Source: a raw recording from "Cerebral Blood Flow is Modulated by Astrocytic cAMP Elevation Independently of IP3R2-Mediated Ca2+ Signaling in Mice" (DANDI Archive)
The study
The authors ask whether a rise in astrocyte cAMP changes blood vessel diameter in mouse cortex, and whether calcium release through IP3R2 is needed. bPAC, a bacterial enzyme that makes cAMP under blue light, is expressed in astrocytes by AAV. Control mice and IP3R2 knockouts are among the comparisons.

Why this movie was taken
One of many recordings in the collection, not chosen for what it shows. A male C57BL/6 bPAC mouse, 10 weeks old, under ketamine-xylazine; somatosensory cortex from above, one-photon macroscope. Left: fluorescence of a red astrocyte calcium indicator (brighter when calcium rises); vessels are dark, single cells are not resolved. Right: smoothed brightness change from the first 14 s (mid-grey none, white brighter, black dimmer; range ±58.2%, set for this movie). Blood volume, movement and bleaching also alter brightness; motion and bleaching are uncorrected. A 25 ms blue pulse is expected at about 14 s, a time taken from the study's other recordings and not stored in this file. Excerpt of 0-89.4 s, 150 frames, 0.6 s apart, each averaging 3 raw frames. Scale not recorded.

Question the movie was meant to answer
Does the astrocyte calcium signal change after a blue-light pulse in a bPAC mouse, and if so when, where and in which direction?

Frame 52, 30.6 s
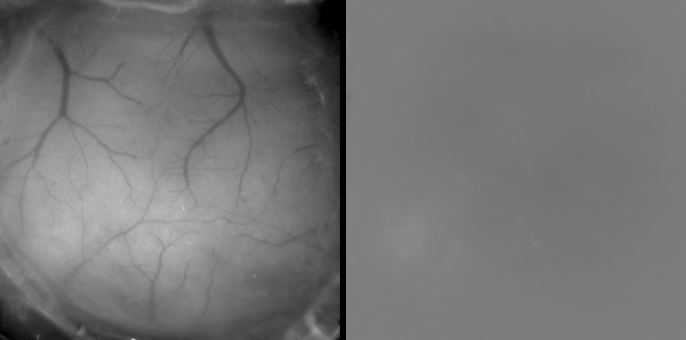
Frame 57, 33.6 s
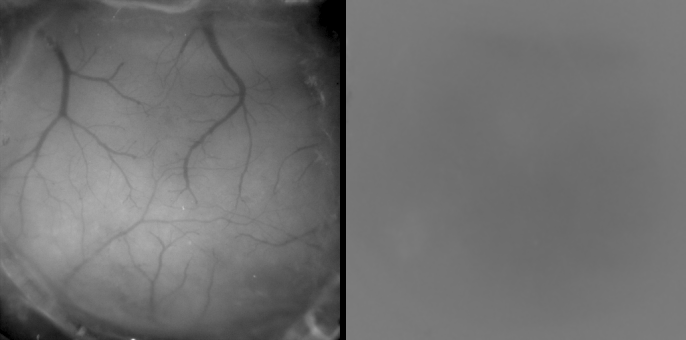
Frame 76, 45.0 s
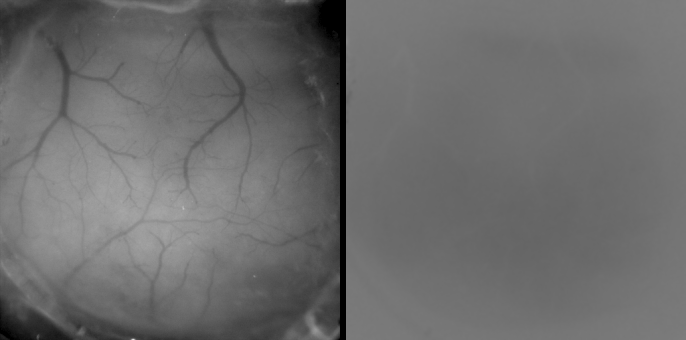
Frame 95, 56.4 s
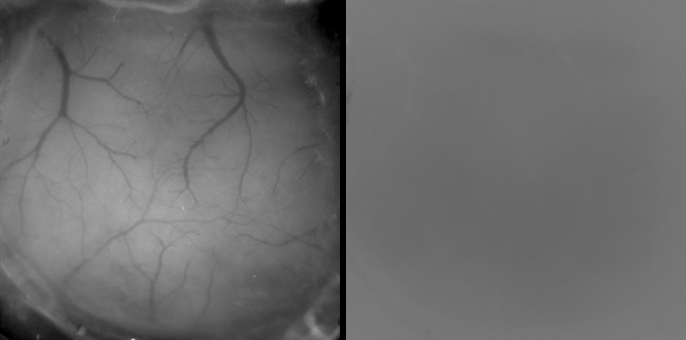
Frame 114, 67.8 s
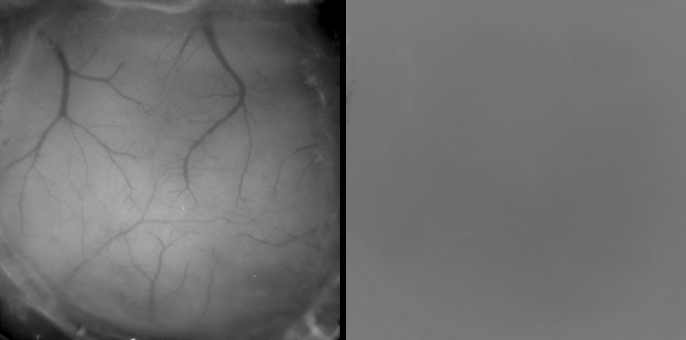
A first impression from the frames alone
The signal sinks below rest and stays there for about a minute. Frames: after the rise clears, the core falls to about 11-12% below rest by 48-51 s, eases to 8-9% and ends at 9-10%. Control mice lose only about 3% by the end, so bleaching probably explains a minor part. Inference: depleted stores, stronger calcium extrusion under lingering cAMP, or a lasting rise in capillary blood volume. The last would link astrocyte cAMP to blood flow without visible pial widening, which bears on the study's main question.

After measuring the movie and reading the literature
Red calcium glow dips after light-triggered surge
After a light pulse meant to raise cAMP in mouse brain astrocytes, the red calcium glow surged and then fell below its starting level, by about 10% for over a minute in one strongly responding mouse and only slightly and briefly in two others; a real calcium drop, dye fatigue or extra blood could each explain it.

First, what could not be tested: no calcium-insensitive red protein, haemoglobin signal, lifetime measurement or no-pulse recording of this mouse is available, and the indicator is unnamed. The cause of the dip is therefore unknown.

The fall itself is real. In the core, the signal crosses baseline near 29 s, reaches -11.7% at about 46 s, eases to -8.9% at 70 s and stands at -9.4% at 88 s. Its excess over either control is -10.4% at 48 s and -6.3 to -7.0% at 88 s. The image does not move, and clipping touches only the peak. Averaging cannot create the dip, but the excerpt hides its end.

It repeats unevenly. All 4 bPAC recordings, from 3 mice, lie below both controls at 48 s: by 10.4 and 6.3% in Ca15, but only 1.2 and 1.5% in the other two mice. It clearly lasts to 88 s only in the 2 recordings from Ca15. In the others it returns to near the control spread of 0.7%, and in recording 20 a back-extended late line leaves -0.5%, no more than control 40's -0.4%. "About a minute below rest" therefore describes one mouse.

In 4 of 4 bPAC movies, the fine pattern of the dip matches that of the rise in the unsmoothed panel (r = -0.72 to -0.91), even after allowing for resting brightness; the two controls give +0.38 and +0.31. Against a purely rise-linked dip, resting brightness is as good a predictor in the main movie. Control-corrected dip/peak also varies from 0.06 to 0.22 across unclipped cortical regions, and reaches 0.33 at the main movie's margin. A second, broad component in Ca15 is likely.

Blood volume is weakened, not excluded: resolved vessels did not widen (-0.1%; an injected 2% reads as 1.4%), but capillaries are unseen. Ordinary bleaching is far too small for Ca15.

A true calcium undershoot has precedent: astrocytes in slices fall below baseline after dopamine, shown by lifetime imaging (PMC5299530). So has dye loss: about 40% of calcium-saturated jRGECO1a bleaches within seconds, while the calcium-free form barely does (PMC4846379). Controls without a rise cannot exclude that, which the first reader missed. Recovery of 25-38% of the peak-linked part argues against wholly permanent loss. I give dye photophysics 35%, true undershoot 27%, blood volume 25%, acidification 8% and drift 5%.

The source paper was not openable. Repeating the pulse at several imaging powers would separate dye loss from physiology.

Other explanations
1. True fall of astrocyte calcium below rest, about 27%. For: local match to the rise, partial recovery, absence in controls; a below-baseline phase was verified by lifetime imaging in slices after dopamine (PMC5299530). Against: one intensity channel cannot separate it from loss of indicator; depletion and extrusion are untested; dimming at the window margin in Ca15 (ratio 0.33 and 0.20) is more than the margin's share of the rise predicts in the main movie.
2. Greater blood volume absorbing the light, about 25%. For: title says astrocyte cAMP modulates blood flow; haemoglobin absorbs 560 nm; Ca15 has a broad component (fit intercept -2.7% against control -1.2%) and the dip follows resting brightness in part. Against: no pial widening; fine match to the rise off vessels. Capillaries are not resolved.
3. Astrocyte acidification dimming a pH-sensitive indicator, about 8%. Untested.
4. Ordinary bleaching, drift, motion or the blue pulse alone, about 5% for Ca15; a larger share of the small dips in the other mice. The late line extended back leaves -7.1 and -6.7% in Ca15, but only -0.5% in recording 20 against -0.4% in control 40, and -1.2% in recording 28. At the controls' rate, the extra brightness would add a few tenths of a percent at most (arithmetic inferred).

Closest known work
Nearest: PMC5299530 (opened, passages): dopamine raises then lowers astrocyte calcium below baseline, verified by lifetime imaging. Same: biphasic sign. Differs: rat hippocampal slice, long drug exposure, lowering linked to D2 receptors rather than direct cAMP. Left as new: the in vivo optical dip after a brief bPAC pulse, cause unknown.
Nearest for the artefact: PMC4846379 (opened, passages): calcium-dependent one-photon bleaching of jRGECO1a and photoswitching of mApple-based indicators. Same: loss linked to the calcium-bound state. Differs: purified protein droplets; indicator here not known to be that one.
PMC13167472 (opened, passages): photobleaching and photoswitching of jRGECO1a and RCaMP3. Differs: no post-transient dip in passages read.
PMC11177117 (opened, passages): wide-field jRGECO1a and GRAB-ACh with haemoglobin darkening and correction. Same: blood-volume confound. Differs: no astrocyte cAMP.
PMC10487464 (opened, passages): optogenetic astrocyte Gq signalling and vessels. Differs: Gq; no such dip in passages read.
PMC12440239 (opened, passages): ChR2 in astrocytes, declining spiking ascribed to possible store depletion. Differs: not a fall below rest.

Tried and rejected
Motion: at most 0.02 px. Display scaling, smoothing and averaging: raw inversion of the left panel agrees; averaging 3 raw frames cannot make a minute-long dip. The excerpt does matter: it ends at 89.4 s of a longer raw file, so the end of the dip is unseen, and the baseline is only 14 s. Ordinary bleaching: too small for Ca15. Pial dilation: none, with injected-widening check. Baseline of the second Ca15 file (core 10098 to 7604 raw units): ambiguous, since order, lamp power and camera offset are unknown and the link to the response weakens with assumed offset. Peak against dose: not decisive. A constant dip/peak ratio across mice: withdrawn; within-movie slopes are alike (0.127-0.156), but control-corrected ratios range 0.06-0.22 in cortex, and from about 0 to 0.33 at the margin. Early-baseline extrapolation: predicts -3.0% at 48 s in the main movie against -11.6% seen, but overpredicts control 11 (-2.9% against -1.2%), so unreliable.

